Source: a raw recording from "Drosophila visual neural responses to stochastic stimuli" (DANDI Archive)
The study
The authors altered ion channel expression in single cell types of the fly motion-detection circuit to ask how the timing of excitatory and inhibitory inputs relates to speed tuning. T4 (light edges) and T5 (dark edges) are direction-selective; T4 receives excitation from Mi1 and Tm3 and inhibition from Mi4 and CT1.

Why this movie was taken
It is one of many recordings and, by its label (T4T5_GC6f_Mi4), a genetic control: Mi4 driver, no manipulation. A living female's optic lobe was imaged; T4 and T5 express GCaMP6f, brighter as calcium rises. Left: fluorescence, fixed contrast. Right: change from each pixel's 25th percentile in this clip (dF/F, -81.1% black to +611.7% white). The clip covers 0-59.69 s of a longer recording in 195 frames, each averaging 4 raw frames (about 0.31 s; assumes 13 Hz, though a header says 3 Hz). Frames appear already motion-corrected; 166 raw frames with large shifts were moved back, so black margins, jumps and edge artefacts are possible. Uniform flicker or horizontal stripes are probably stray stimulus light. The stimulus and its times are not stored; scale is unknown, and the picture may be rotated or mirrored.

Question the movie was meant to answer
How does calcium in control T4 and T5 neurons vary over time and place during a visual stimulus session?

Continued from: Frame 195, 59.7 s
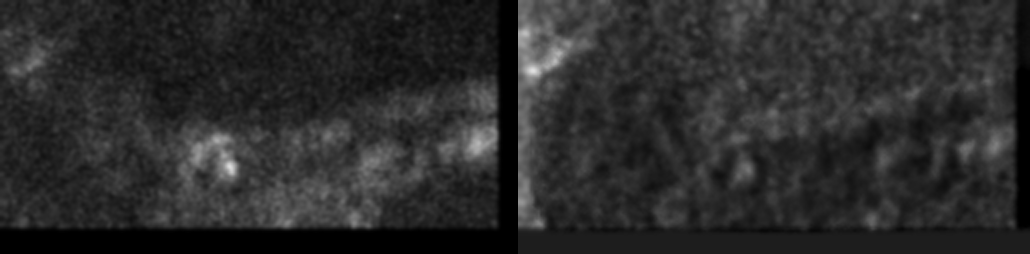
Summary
T4 and T5 compare signals from neighbouring points of the eye. From other work, correctly timed excitation and inhibition let preferred motion depolarize them, and GCaMP6f reports the resulting calcium. In this control fly, the neurons rested until about 9 s, apart from one brief event at 7.1 s. Four orderly sweeps followed: inward from the dimmer end at 11.4-13.2 s and 23.7-25.5 s, and outward toward it at 32.6-35.7 s and 46.2-48.0 s. Light over unlabelled tissue climbed around the first and third sweeps and fell around the second and fourth, so the best explanation is a light then a dark edge moving one way, then both moving the other way. Three of four other control flies show the same light changes at the same times, which points to the stimulus. From 57.2 s the early responses of 9-11 s began to repeat. Scattered activity between sweeps had no clear edge. No stimulus record confirms this, and tissue movement sharpened or blurred some handovers.

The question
The movie answers this partly. Calcium in control T4/T5 neurons varies in sparse, local bursts, mostly lasting under 2 s, that rise well above a quiet baseline and often halve in about 0.3 s. At 0.0 s the neuropil is near rest. At 12.6 s lower-edge branches dominate, at 24.3 s a bar with branches at the dimmer end, at 35.4 s a looped group farther out, and at 47.1 s the upper arch, while most of the neuropil stays quiet. Background light suggests T4 drive when it climbs and T5 drive when it falls, but the indicator cannot separate the types, and screen direction and edge speed are unknown. One control clip also cannot show what altering channels would do.

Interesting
1. The two inward sweeps followed one path along the lower edge, and the two outward sweeps another along the upper side, whatever the edge's contrast (13.2, 24.9, 35.4 and 47.4 s). T4 and T5 preferring one direction share a lobula plate layer in other work (PMC5582866), so two opponent layers may be answering. Confidence is moderate for the pattern, low for the layers, since the separation is less clear in two other control flies. Testing needs stimulus times and layer-specific drivers.

2. Lower-edge branches flickered on and off while the background light was high and steady (14-20.5 and 41.8-45 s) but were quiet in the steady low periods before 8 s and at 27-32 s. A lit screen may sustain activity in some cells, or weak unseen motion may drive them. Confidence is moderate for the pattern, low for the cause. Long static light and dark screens, with behaviour recorded, could test this.

3. Some of the strongest responses arose where resting fluorescence was dim (24.3 and 35.4 s), while the brighter strata often changed little. These regions may be different compartments, or the strata may have viewed less of the stimulus. Confidence is low for the explanation. A structural marker and full-field gratings in each direction could test this.

